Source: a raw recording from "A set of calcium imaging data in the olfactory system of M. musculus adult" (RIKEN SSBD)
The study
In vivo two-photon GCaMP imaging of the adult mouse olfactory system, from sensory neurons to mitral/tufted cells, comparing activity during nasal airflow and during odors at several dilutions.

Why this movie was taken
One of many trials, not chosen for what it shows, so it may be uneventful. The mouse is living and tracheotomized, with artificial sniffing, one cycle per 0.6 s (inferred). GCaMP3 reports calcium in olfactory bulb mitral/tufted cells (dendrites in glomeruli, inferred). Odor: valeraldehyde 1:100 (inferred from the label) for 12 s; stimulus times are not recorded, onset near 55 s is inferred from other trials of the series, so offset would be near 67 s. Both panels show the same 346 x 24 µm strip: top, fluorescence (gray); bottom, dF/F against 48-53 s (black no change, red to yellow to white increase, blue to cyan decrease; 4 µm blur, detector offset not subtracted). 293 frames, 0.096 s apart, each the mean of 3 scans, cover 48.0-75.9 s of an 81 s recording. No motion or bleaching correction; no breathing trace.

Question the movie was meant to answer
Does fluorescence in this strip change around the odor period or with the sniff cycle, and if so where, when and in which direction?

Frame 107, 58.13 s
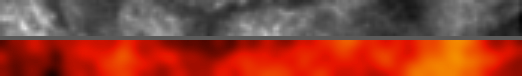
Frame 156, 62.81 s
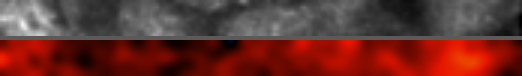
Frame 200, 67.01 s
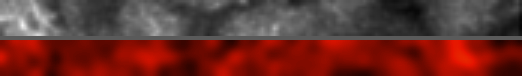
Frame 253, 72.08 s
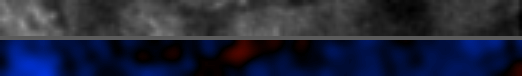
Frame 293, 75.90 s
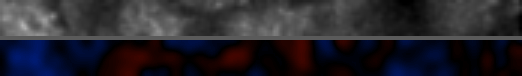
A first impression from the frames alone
The airflow swing nearly vanishes in one odor-driven glomerulus while it persists in another. Measured in the notes: after odor the swing in the brightest patch falls to about a fifth of its pre-odor size until about 72 s, although the far third, on the same airflow, keeps its swing. Three repeat trials agree. Inference: odor and airflow may use the same adapting transduction in the sensory neurons of this glomerulus, so odor temporarily blinds it to airflow. Persistent inhibition or loss of presynaptic release would look the same. Loss in one patch only argues against a global focus or pump change.

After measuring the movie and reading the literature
After odor, some bulb patches stop following airflow
In four of four trials in one strip of one mouse's olfactory bulb, four measured patches nearly or largely stopped pulsing with each artificial sniff for a few seconds after a 12-second odor while two others kept pulsing; the cause is untested.

The tests that would decide the cause, or even show that the effect belongs to the odor, cannot be run here: there are no blank trials, no ineffective odors, no other dilutions, no sensory axon imaging, no inhibition block and no reference signal insensitive to calcium.

What is seen is clear. Before the odor every patch of this strip pulses with the artificial sniff, about 1.67 times per second. After the odor, the brightest patch falls to 0.19 of its earlier swing, and to 0.24, 0.02 and 0.34 in the three repeats. The right-hand patch stays at 0.81-1.41. Stretches within the pre-odor period vary only 0.67-1.19 in the bright patch, and a full-size swing added to its post-odor trace is recovered. The first reader's measurement stands in 4 of 4 trials, all from one field.

The description needs correcting. The loss is not in one patch: two middle patches and a dim gap also fall, to 0.24-0.38 on average, in 4 of 4 trials. D keeps its swing in 4 of 4, and F does too except for its first 1.2 s in trial 9. Recovery is graded, and the bright patch has regained only about half at 72-76 s.

Could the processing have made this? Averaging three scans, smoothing and gamma act equally on all frames and cannot create a loss in some patches only. The left patch has no saturated pixels before or after odor. The excerpt does limit us: 7 s of baseline, and it ends before full recovery. Uncorrected motion is a real concern. After odor the losing side shifts by about 1 px or more in x and the spared side hardly at all. The shift is near 1 um, and depth is unknown, so I keep motion or focus at about 8%.

The mechanism is open. The bright patch drops 18-24% in mean and its slow fluctuations shrink to about a quarter, which looks like general quieting. But the middle patches lose the swing without a drop in mean, and slow fluctuations also fall partly in spared patches. Odor drive gives no clean rule: by dF/F the spared patches are driven more, in absolute fluorescence the bright patch is driven most. Its pre-odor phase, close to its odor phase, even allows that its 'airflow' swing was trace odor.

The nearest opened paper, PMC4585128, shows lasting loss of M/T odor responses after long odor. The patchy loss of the airflow swing is what remains as new, but the probable source paper and two close papers could not be read.

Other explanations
1. Shared, adapting transduction in sensory neurons (first reader): ~15-20%, inside the 45%. For: patch-dependent, recovers in seconds, A has the largest absolute odor response. Against: weakly driven B, C, G lose it too. Needs sensory axon imaging; cannot be run.
2. Bulbar inhibition: ~35%. For: A's undershoot and quieting. Against: no fall in mean in B and C. Needs GABA block; cannot be run.
3. A's 'airflow swing' was a response to trace odor, and A adapted: ~15%, inside the 45%. For: A's pre-odor swing leads C by 72-80 degrees, near its odor phase (87-90) and the odor phase of D and F (63-78). Against: B and C have another phase and also lose the swing.
4. Motion or focus: ~8%. Against my reading: the losing side moves more. Post-odor x shift is -0.9 to -1.8 px in A and -0.5 to -1.3 px in B-C but only -0.3 to +0.2 px in D-F; y shift is similar (-0.6 to -1.1 px in A and D-F). Depth is unmeasurable. For biology: shifts are about 1 um against patches tens of um wide, and sniff-locked motion is small everywhere (0.03-0.26 px).
5. Pump change: ~2%. D keeps its swing in the same frames, 4 of 4; F does after the first 1.2 s.
6. GCaMP floor: may add in A; cannot explain B and C, whose mean does not fall.
7. Saturation: 0% of A pixels before or after odor, 1.1-1.5% during odor. No duplicate frames.

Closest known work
Nearest opened: PMC4585128 (Ogg 2015, passages read): 30 s odor reduces later M/T GCaMP2 odor responses to 70% at 1 min, recovering by 6 min; its title attributes this to reduced peripheral input. Same: post-odor loss of M/T glomerular signal. Differs: tested with odor, not airflow; minutes, not seconds. Left as new, if not in unread papers: loss of the airflow-locked swing in some patches and not others.
- PMC8059884 (2021, passages read): suppressive M/T calcium responses nearly always come with suppressed glutamate input. Differs: during odor.
- PMC5719977 (2017, passages read): mitral cells adapt in 40 s odor. No airflow test in passages read.
- PMC13116878 (2026, passages read): airflow drives basal glomerular activity. No post-odor loss in passages read.
- PMC7378796 (2020, passages read): sniff-locking; no post-odor loss in passages read.
- PMC4672005 and PMC3610170 (passages read): adaptation across sniffs; sniff-driven signals without odor.
- Not opened: PMC3761593 (odor afterimage, 2013) and PMC4299258 (odorant receptors and mechanosensitivity, 2015), not in the open collection, and Iwata 2017. These are the likeliest places for overlap.

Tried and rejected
- 'Only one patch loses the swing' (first reader): rejected, four of the seven measured regions lose most of it.
- My own earlier claim that the patches with the largest odor responses are spared: withdrawn as general, true for dF/F but not for absolute fluorescence.
- My own earlier claim that spared patches shift about as much in x: wrong.
- My own earlier use of quieting as unique to A: narrowed; slow fluctuations fall in D, F and G too, though less.
- Undershoot depth does not predict loss (rho 0.02); column correlations use spatially dependent samples, so p values mean nothing.
- Phase correlation failed on a library option; replaced by gradient fitting (a known 1.0/0.5 px shift recovered as about 1.0/0.5) and integer correlation.
- Literature searches for the source and for airflow/odor cross-adaptation in mice gave nothing direct; an eleventh was refused.

